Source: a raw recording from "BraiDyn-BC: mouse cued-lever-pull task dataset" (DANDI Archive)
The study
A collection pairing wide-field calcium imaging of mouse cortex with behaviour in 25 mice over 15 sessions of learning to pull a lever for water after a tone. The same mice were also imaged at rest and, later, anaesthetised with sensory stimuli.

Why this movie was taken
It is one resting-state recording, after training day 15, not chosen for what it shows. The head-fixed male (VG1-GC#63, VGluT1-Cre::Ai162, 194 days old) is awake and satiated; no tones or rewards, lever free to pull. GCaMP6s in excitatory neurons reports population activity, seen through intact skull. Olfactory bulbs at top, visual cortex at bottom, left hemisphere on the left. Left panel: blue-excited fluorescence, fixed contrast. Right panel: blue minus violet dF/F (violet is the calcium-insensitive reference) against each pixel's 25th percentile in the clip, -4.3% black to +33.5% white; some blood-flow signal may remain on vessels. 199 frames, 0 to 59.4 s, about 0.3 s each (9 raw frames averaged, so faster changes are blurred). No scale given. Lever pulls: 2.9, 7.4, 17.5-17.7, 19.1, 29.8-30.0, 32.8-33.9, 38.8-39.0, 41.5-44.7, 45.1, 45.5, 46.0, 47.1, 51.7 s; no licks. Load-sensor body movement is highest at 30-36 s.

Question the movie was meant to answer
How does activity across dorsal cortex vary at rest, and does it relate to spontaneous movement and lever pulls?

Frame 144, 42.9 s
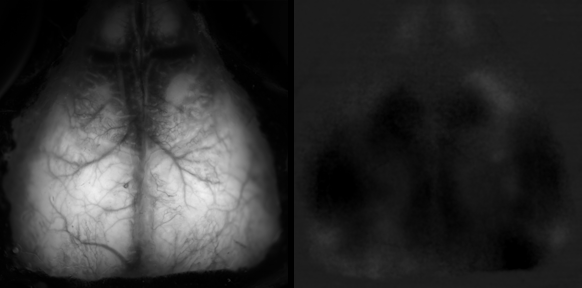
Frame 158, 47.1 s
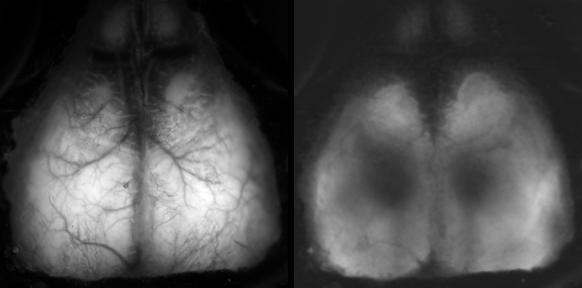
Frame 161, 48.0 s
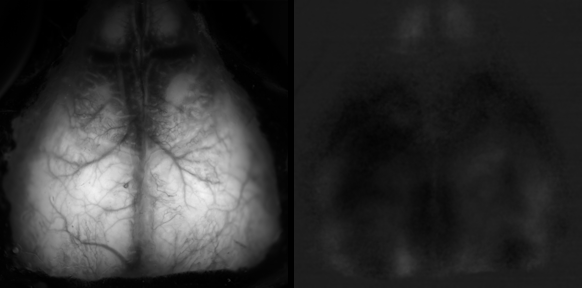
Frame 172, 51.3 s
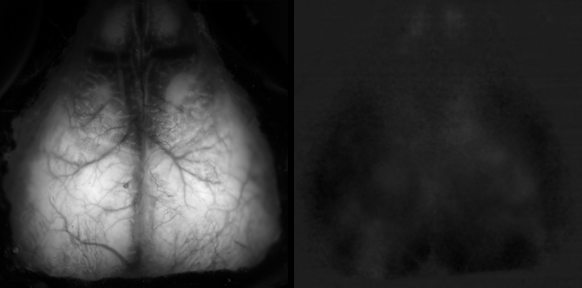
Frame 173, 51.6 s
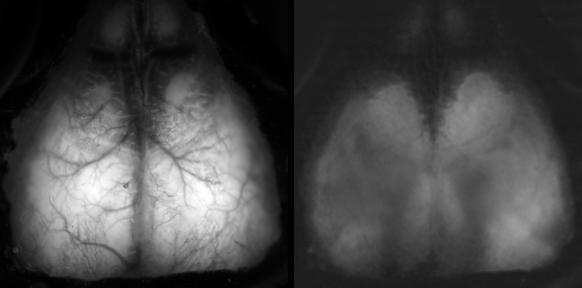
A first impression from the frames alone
Central body-map zones are left out of a near-cortex-wide burst as compact mirror-image holes. At 47.1-47.4 s frontal, lateral, retrosplenial and visual cortex are all active, but two rounded zones at matching sites stay much dimmer. The same zones are among the brightest cortex at 8.4 and 33.9 s, so weak expression or poor optics cannot explain the holes. The load sensor shows little body movement here. Either limb and trunk afferent input is missing, or these fields are actively suppressed (surround inhibition, sensory gating) while other cortex is driven. The holes persist over two frames with soft round borders, which favours a real functional territory. The cause is inference.

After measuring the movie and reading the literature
Body-map patches stay dim when body is still
During one brief, nearly cortex-wide burst of activity in a resting mouse, two matching patches, probably serving the hindlimbs and trunk, stayed dim; such hollow bursts mostly occurred when the body was barely moving, but why the patches stay dim was not tested.

The observation is real. At 47.1-47.4 s frontal, lateral, retrosplenial and visual cortex are active together while two mirror-image ovals stay dim, about 4% against 12% around them. The hole is present in blue fluorescence alone and the implied violet signal is near zero there, so it is not a blood-volume shadow. The same pixels outshine their surround at 9.3 s, so expression and optics are not the cause. The patches are not silent; they rise about 3 points with the burst. Frame averaging over 0.3 s, with a lag of about 0.1 s, can make burst onsets look hollow, but not a two-frame hole that never fills.

It is not unique. Holes appear at 45.0 and 46.2 s, in the same mouse's task session at 25.5-26.1 s, and more broadly in a second mouse. Two other awake mice do not show it, though they had one low-movement burst between them, which was not hollow.

First, what was not tested or failed. No limb stimulus, limb video, 30 Hz data or inhibitory signal was available, so the hindlimb/trunk identity, missing input and suppression are all inference. Corrected signal in the patches follows the load sensor better than the surround does in only one of five awake movies. Given the surround, the patch-load correlation is 0.70 in this movie and 0.39 in #48, but 0.25, 0.07 and 0.02 in the other three, none distinguishable from shifted load traces.

What holds is a burst count: 9 of 13 low-load bursts were hollow against 1 of 38 higher-load bursts. Twelve of those 13 come from two mice (#63 and #51), and the cut-offs were chosen after seeing the data. I therefore claim an association between hollow bursts and stillness in those two mice, and favour weak recruitment of a body map when the body is still. A full burst at 51.6-51.9 s despite load 0.1, and a residual of up to 3.0 SD below a movement model, show this is incomplete. An arousal or premovement state is a live alternative.

Active suppression is not shown. At 47 s the patches rise and stay above their quiet floor. One task event does show them falling while cortex rises, but no deeper than after another burst and during decay of an earlier transient.

The source passages read do not report this. The nearest paper opened, PMC9671502, already shows stillness and a negative premovement phase before lever pulls, with limb cortex most informative; PMC5883328 shows limb and barrel cortex dissociating with running. What is left is the single-event picture of the hole: an illustration, not a mechanism.

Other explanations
1. Arousal or premovement burst type that happens to occur at low movement, not missing input, about 22%. For: holes sit around lever pulls (45.1, 46.0, 47.1 s; task 26.0 s); published data show less body movement and a negative phase before pulls (PMC9671502); the movement specificity of the site fails in three movies. Against: many pull-linked bursts fill the centre, e.g. 29.8 and 51.7 s. Not separable without video.
2. Active suppression or surround inhibition, about 12%. For: residual of 1.7-3.0 SD below the model at 158-159; in the same mouse's task movie the centre falls 1.3 points at frame 86 while global rises 1.1, and is -1.7 at frame 87 with global 4.6. Against: at 47 s the centre rises with the burst (0.8 to 3.5), above its quiet floor (-2.5 to -2.8). The task dip (-3.0) is no deeper than the floor of -4.1 at frame 92 and follows a decaying transient. The centre falls while global rises in only 1 frame step of the main clip, and not in this event. Excitatory calcium cannot show inhibition directly.
3. Lag plus 0.3 s averaging, about 3%: explains hollow onsets, not a two-frame hole that never fills.
4. Blood-flow or subtraction artefact, about 2%: the hole is in blue alone; violet near zero.
5. Weak expression, optics, clipping or baseline choice, about 1%: same pixels exceed the ring elsewhere; no clipping here.

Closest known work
Nearest: PMC9671502 (passages opened), wide-field calcium imaging of self-initiated lever pulls. Same: body movement decreases before pulls; limb cortex is generally the most informative area and has larger oscillations than visual cortex; after a lockout the data show one negative phase before pulls. Differs: trial averages over seconds, no compact bilateral hole in a cortex-wide burst. Left as new: only the single-event picture of the hole and its count against load.
PMC5883328 (passages opened): voltage imaging; running correlates positively in limb sensorimotor cortex and negatively in barrel cortex. Same: limb and barrel territories dissociate with movement. Differs: locomotion, no hole.
PMC7332290 (passages opened): example GCaMP correlation maps for tongue, whisker and hindlimb movement. Differs: no exclusion event.
PMC10120783 (passages opened): S1 nodes most active relative to rest in steady walk. Differs: walking, ICA nodes.
PMC5328594 (passages opened): spontaneous motifs with hindlimb and trunk ROIs. Differs: spike-triggered; no such hole in passages read.

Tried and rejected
Haemodynamic cause: implied violet near zero at the holes. Data faults: no duplicates, saturation or clipping at these frames. Limb localisation from the anaesthetised session: whisker-triggered average was cortex-wide and no limb stimulus was given. Active dip below floor at 47 s: not shown. Site-specific movement coding in all mice: failed in three of five movies. Last literature search returned nothing because the allowance was used up.

